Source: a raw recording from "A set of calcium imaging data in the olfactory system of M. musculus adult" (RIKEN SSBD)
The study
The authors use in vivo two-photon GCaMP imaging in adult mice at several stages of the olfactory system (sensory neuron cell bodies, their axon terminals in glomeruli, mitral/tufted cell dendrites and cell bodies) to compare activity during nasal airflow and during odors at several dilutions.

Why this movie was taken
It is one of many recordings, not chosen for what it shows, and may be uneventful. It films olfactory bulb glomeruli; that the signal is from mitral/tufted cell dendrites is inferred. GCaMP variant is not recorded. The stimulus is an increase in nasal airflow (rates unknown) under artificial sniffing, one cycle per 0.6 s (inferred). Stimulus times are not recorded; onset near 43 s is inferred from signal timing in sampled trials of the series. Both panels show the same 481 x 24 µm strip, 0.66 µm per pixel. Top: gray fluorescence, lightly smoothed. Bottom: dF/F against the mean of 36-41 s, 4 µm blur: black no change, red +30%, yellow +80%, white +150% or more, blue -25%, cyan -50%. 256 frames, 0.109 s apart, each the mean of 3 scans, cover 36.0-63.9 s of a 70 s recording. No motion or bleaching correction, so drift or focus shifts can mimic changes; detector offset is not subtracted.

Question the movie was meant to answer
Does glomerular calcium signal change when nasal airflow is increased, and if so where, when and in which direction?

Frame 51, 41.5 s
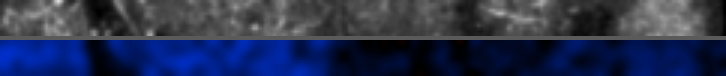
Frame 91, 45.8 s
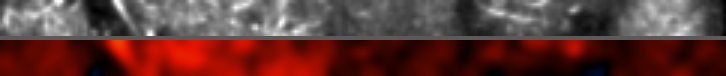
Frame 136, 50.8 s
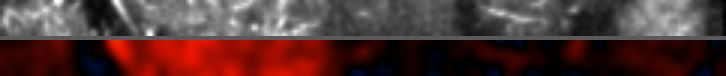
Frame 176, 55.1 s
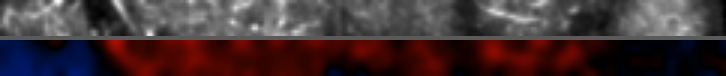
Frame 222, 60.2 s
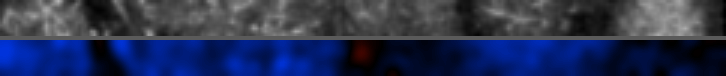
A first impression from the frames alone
Tonic and sniff-locked components of the response separate: the raised floor decays while the swing per sniff persists. The frames and kymograph show an abrupt rise at about 43.4 s to nearly +50%, with troughs staying high for the first sniffs. Peaks then fall (about +29% at 46 s, +22% at 50.8 s, +17% at 55 s) while the peak-to-trough swing stays near 20 points, about the resting swing. Most of the gain is therefore an added level that adapts, with little lasting increase in the phasic signal. Inference: sensory neurons may adapt tonically to flow or ambient odor, presynaptic inhibition may build up, or bulb output may adapt. A nonlinear or slow indicator, or residual calcium, could also reshape floor and swing.

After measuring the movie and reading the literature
Airflow raises glomerular level and sniff rhythm together
In one recording of a mouse olfactory bulb, a step up in nasal airflow brightened glomeruli abruptly and then faded over seconds; in 4 of 5 regions the sniff rhythm was not independent of that level but rose and fell with it, and in the region the first reader described it looked steady mainly because most of it was there before.

The olfactory bulb carries a rhythm imposed by each artificial sniff. The first reader saw that, when nasal airflow steps up, one region brightens and then declines while the swing per sniff seems unchanged, and proposed an adapting tonic part separate from a stable phasic one.

First, what could not be tested: there is no second airflow trial, flow trace, axial-drift check or sensory-terminal recording. One needed test went against a strong statement: in the reader's region the swing is indistinguishable from a fixed fraction of total brightness (gray exponent 1.19±0.15).

The visible course is real: peaks of 47-48% at onset, 28% at 46 s, 21% at 50.8 s, 17% at 55 s. Lateral motion, bleaching, saturation and repeated frames do not explain it. Three-scan averaging attenuates the 0.60 s rhythm by a constant amount and cannot make swing vary between epochs.

The separation does not hold there. Swing is 17.1 at rest, 21.7 early, 20.2 late and 13.2 after offset, in the same direction in 10 of 10 strips. It follows the mean level (slope 0.27±0.02); epoch adds nothing, and a simulated constant swing gives almost no slope. With autocorrelation respected, p is 0.06, the floor of that test. Most of the swing pre-existed, so it looked stable.

Across the strip, 4 of 5 regions show positive coupling; the left glomerulus does not. In mid, C and D the slope exceeds proportionality in both displays. Against a strictly shared decay, D keeps 43% of its excess swing but only 17% of its excess mean. Phase also shifts later in flow and earlier afterwards.

In the amyl acetate trial the reader's region stays flat with constant swing, so its changes are stimulus-linked. The one strong odor responder does the reverse, swing growing as level falls.

My explanation, inferred and at 0.5: a sniff-modulated airflow drive adds to the resting rhythm and adapts, outlasting the step. Cause and site are untested. A brightness factor (in the reader's region), supralinear indicator and changing delivered flow remain possible.

The source paper could not be read. Nearest opened work is PMC3398873, which already separates tonic and phasic glomerular components under odor and varies flow rate; mitral responses to clean airflow are in PMC3027679. What is left as new is the joint time course over a 12 s airflow step and the undershoot afterwards, from a single trial.

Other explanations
1. Separate adapting tonic and fixed phasic parts (first reader). For: swing stays within about 20% of rest late in flow; D's excess swing outlasts its excess mean; left glomerulus decouples. Against: constant swing rejected in the reader's region, and swing drops after offset in 10 of 10 of its strips. About 0.12 for the reader's region; weak partial separation is open in D and left.
2. A factor multiplying total fluorescence (excitation, focus, motion gain). For: the reader's region is consistent with it once the gray black level is used; detector offset unknown. Against: mid, C and D exceed proportionality in both displays, left falls below it; regions differ in phase; lateral shift is at most about 0.1 pixel; no such change in the odor trial. My earlier statement that proportionality is exceeded in four regions holds only in the bottom panel; in gray it holds in three. About 0.15 as the main cause in the reader's region.
3. Indicator kinetics. A linear slow indicator scales the rhythm by a fixed factor, so it cannot change swing over time or give a 12 s decay, and linear deconvolution would not decide the question (reasoning, no indicator data). Supralinear GCaMP could itself bend swing upward with level and so produce part of the slope; saturation predicts the reverse. About 0.13.
4. Delivered airflow decays during the step or falls below rest after it. Not testable without a flow trace. Left keeps a swing of 20-24 after offset, so sniffing did not stop. About 0.1.

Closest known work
NEAREST: PMC3398873 (opened): anesthetized rats, artificial sniffing, voltage-dye imaging. Odor responses have a tonic part with a superimposed sniff-locked phasic part; tonic mainly follows flow rate, phasic mainly inspiration volume and to a lesser extent flow. Same: the split, artificial sniffing, flow as variable. Different: odor rather than airflow alone, 2 s stimulation, no time course of the two parts. Left as new: only their joint course over a 12 s airflow step and the undershoot after it, in one trial.

PMC3027679 (opened): rats with deodorized air. 27% of mitral cells change when airflow is switched on; slow LFP modulation amplitude did not differ with flow rate. Same: airflow without odor. Different: spikes/LFP, no adaptation time course.

PMC8059884 (passages): glomerular glutamate and calcium; tonic, inhalation-coupled, adapting and facilitating responses vary by glomerulus and odorant. Different: odor, no airflow step.

PMC7378796 (passages): resting sniff-locking of sensory terminals and mitral/tufted calcium. No airflow step.

Abstract only: PMC4585128, habituation after 30 s odor attributed to peripheral input; PMC8474650, bulb contribution to odor adaptation.

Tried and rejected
Lateral motion: at most about 0.1 pixel. Bleaching: no such decline in the odor trial's same regions. Repeated frames, saturation: none of consequence. Constant swing: rejected by simulation. Proportionality to brightness: NOT rejected for the reader's region, rejected as sufficient for mid, C, D. Dark gap is uninformative, it carries rhythm itself (17-24%). Raw-data processing: frames average 3 scans (0.109 s), a fixed attenuation of a 0.6 s rhythm of about 5% that cannot vary with epoch; 5.5 samples per cycle, so fits rather than peaks and troughs were used, with one- and two-cycle windows agreeing; region averaging could hide mixed cells, though 10 of 10 strips agree; the excerpt starts at 36 s and ends at 63.9 s, so full recovery is not seen. Bottom-panel values above 80% clip in my decoding (odor mid), so gray was used there (swing 25 to 60 to 47). Decay fits for mid and D are poorly constrained and unused. One script failed on a syntax error.

